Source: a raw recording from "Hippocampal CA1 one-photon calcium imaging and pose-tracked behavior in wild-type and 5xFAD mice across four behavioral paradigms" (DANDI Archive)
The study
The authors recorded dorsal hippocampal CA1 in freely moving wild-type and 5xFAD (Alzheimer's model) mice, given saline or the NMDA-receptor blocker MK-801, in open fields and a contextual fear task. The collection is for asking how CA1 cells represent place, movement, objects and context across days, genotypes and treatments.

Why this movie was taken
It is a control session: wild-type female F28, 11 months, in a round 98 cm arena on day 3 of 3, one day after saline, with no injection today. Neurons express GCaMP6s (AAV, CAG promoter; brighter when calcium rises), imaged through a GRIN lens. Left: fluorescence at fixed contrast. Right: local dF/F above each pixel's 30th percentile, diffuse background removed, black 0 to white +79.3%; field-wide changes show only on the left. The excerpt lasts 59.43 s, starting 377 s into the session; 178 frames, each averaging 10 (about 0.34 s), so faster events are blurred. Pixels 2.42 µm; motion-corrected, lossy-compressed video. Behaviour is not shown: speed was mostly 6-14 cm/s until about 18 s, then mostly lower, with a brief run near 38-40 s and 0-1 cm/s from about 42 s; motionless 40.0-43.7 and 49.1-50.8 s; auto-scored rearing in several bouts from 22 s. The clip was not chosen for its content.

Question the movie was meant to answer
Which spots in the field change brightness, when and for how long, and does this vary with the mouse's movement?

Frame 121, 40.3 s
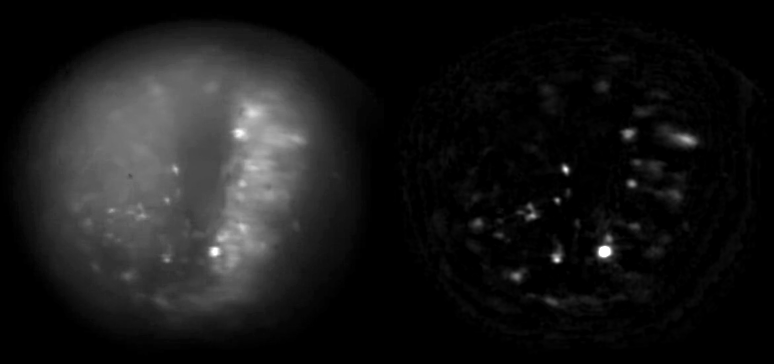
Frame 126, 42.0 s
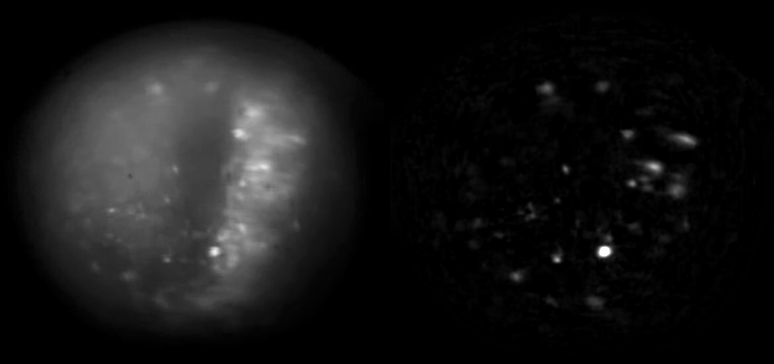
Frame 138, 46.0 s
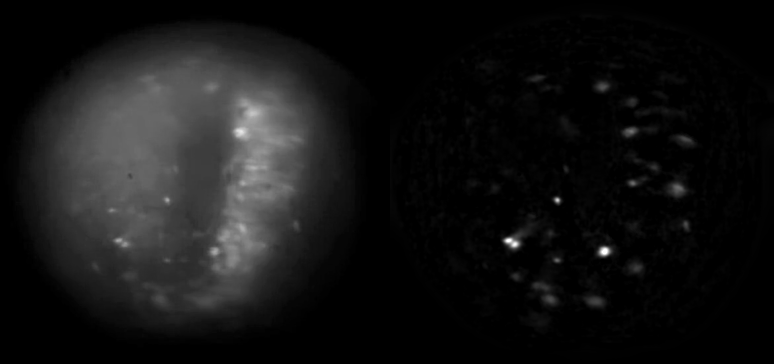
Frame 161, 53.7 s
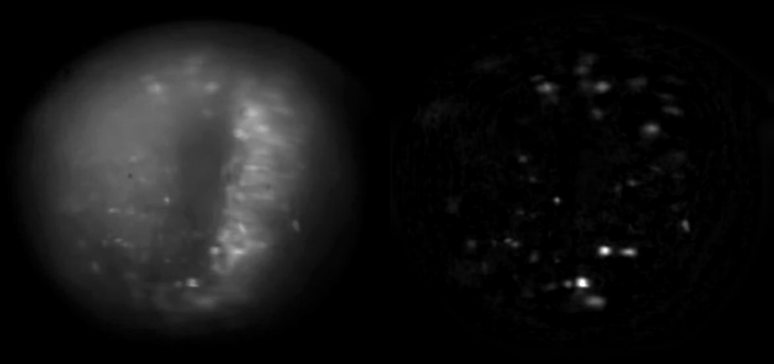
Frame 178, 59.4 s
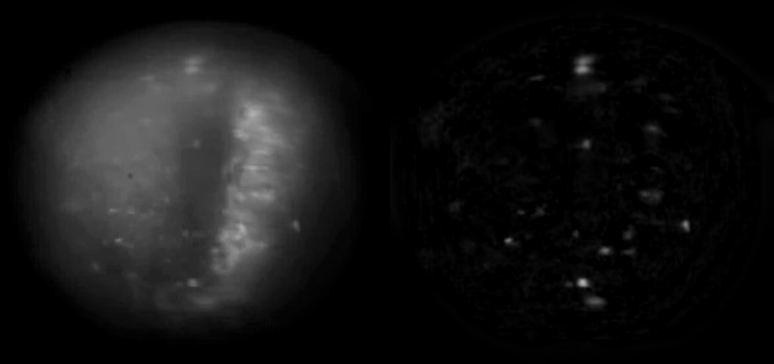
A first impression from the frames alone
A signal that stays raised through the mostly still period. Seen: a faint elongated spot becomes visible around 42 s, soon after the mouse stops, and is present in every sampled frame to 59.4 s, where it is among the clearer remaining signals. It is weak or absent in the sampled frames of the walking period. Most other spots halve in 2-3 s. Known: other work describes some hippocampal interneurons that are more active in immobility than in locomotion. Inference: it could be such a neuron, a repeatedly firing pyramidal cell, or slow focus drift bringing a structure into view. The notes do not mention it.

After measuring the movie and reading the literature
One spot slowly brightens as the mouse settles
In one minute of recording from a mouse's hippocampus, one cell-sized spot of 134 slowly rose to about two and a half times its earlier signal above background as the mouse slowed and stopped, but its link to stillness is no better than a slow trend over time.

The tests that would show an immobility cell cannot be run here: the clip holds one long stop, ends before walking resumes, and carries no cell marker. The test that could be run went against it. With linear trends removed, the spot's correlation with smoothed speed is -0.18, only rank 37 of 134 spots.

What is seen is narrower. One soma-sized spot on the outer edge of the bright flank stays in place and remains raised from 42 s to the end. It does not first appear then. In plain fluorescence it is visible from the start; the right-hand panel subtracts a baseline that hides it. It begins to brighten at about 20 s, passes a hump at 28-29 s, weakens until about 38 s, then climbs to a plateau from about 48 s, with a further rise at the end.

Processing could produce part of this. The display baseline creates the apparent absence while walking, and 10-frame averaging hides events faster than 0.34 s but cannot make a 40-s ramp. Excerpting one minute makes any slow drift line up with a mouse that happened to slow down. Falling haze supplies a third to a half of the contrast gain; the raw core rises only 18-20%. Still, flux above a fitted local surface rises about 2.5-fold, well beyond the drift at five nearby empty positions. Simple refocusing is unlikely: blurring the late spot down to its early amplitude would widen it to about 5.4 by 4.4 px, whereas early width was 3.9 by 2.4. Local tilt at the rim remains possible. I infer a slow calcium rise in one labelled cell.

For a link to stillness, it has the most negative correlation with smoothed speed of 134 spots, -0.86, and phase-randomised traces rarely match that (p = 0.001). Against it, random walks reach it 5% of the time, elapsed time fits better (0.92), contrast rose after the 7 cm/s bin, and fell during slow movement from 30 to 36 s. No other movie of five repeats it; two filtered hits in the same mouse's other session rise abruptly.

Cells more active at rest are known. The nearest opened paper found 8 of 28 CA1 oriens/alveus VIP cells with larger signals in immobility; about 4-5% of CA1 PV and SOM cells slow with speed. Those were identified cells over many bouts. This spot could also be a pyramidal or a non-neuronal cell. No source paper was found, and the record does not mention it. It is a minor lead for whole-session analysis.

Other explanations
1) Slow focus change: about 10%. For: rim position, smooth trace, posture may have changed ('rearing' scored 42.9-59.4 s at 0-1 cm/s). Against: width test above; a distant dark speck keeps its contrast at about -0.19 to -0.21. Local tilt or vignetting at the rim is not excluded.
2) Falling haze unmasking a steady spot: contributes but is insufficient. Whole-field brightness correlates -0.89 with contrast and -0.64 even with the raw core, yet the raw core rises while the ring falls and flux above a fitted surface rises.
3) Pyramidal or place cell firing repeatedly, or holding slow calcium, where the mouse settled: about 30%. For: one place, one long stop. Against: no discrete transients, very slow falls. Position within the zone was not available.
4) Immobility-active interneuron: about 12%. For: sign, sustained level, no clear transients. Against: the detrended test and the movement bouts above; no marker.
5) Astrocyte or other non-neuronal labelled cell, or a calcium-loaded unhealthy neuron: about 15%. CAG is not neuron-specific (established knowledge). Untested.
Remaining share: a slow neuronal drift unrelated to behaviour, or display and compression effects.

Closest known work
PMC6261953 (opened, passages read), the nearest: 8 of 28 CA1 oriens/alveus VIP cells had larger calcium signals in immobility than locomotion (100 vs 30% dF/F), corresponding to VIP long-range projecting cells. Same: CA1, signal higher when still. Differs: identified cells, head-fixed, two-photon, many bouts; here one unidentified spot and one stop. What is left as new is only the tens-of-seconds ramp in one spot, which is not established as behaviour-linked.
PMC10808551 (opened, passages): 3.9% of PV and 5.3% of SOM CA1 interneurons negatively speed-modulated; it cites Arriaga and Han 2017, which I did not open.
PMC7046583 (opened, passage): trilaminar cells fire about twice as fast in quiet wakefulness as in movement.
PMC6428725 (opened, passages): state-dependent calcium in CA1 interneurons; no slow ramp in the passages read.
PMC13400744 (not opened, abstract opening): CA1 place cells still encode location in immobility.

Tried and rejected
Speed-lag sweep: correlation strengthens with smoothing (-0.75 at 0.5 s to -0.91 at 12 s), as for any slow trend, so no time constant is claimed. Circular-shift null: 4 spots below -0.7 against mean 0.08, max 1; bright spots below -0.6, 6 against mean 1.26, max 4; with one main slowing this cannot separate speed from time. 2 of 134 spots correlate with time above 0.9 in size. A regional shift estimate near the spot drifted about 1 px at 24-38 s; fitted spot position did not follow it, so probably other spots changing (inference). 'Rearing' label: contrast 20.1 during against 14.7 otherwise after 20 s, confounded with time. Cross-session match failed. An earlier draft called the other4 hits transient before I had plotted them; they are now plotted.

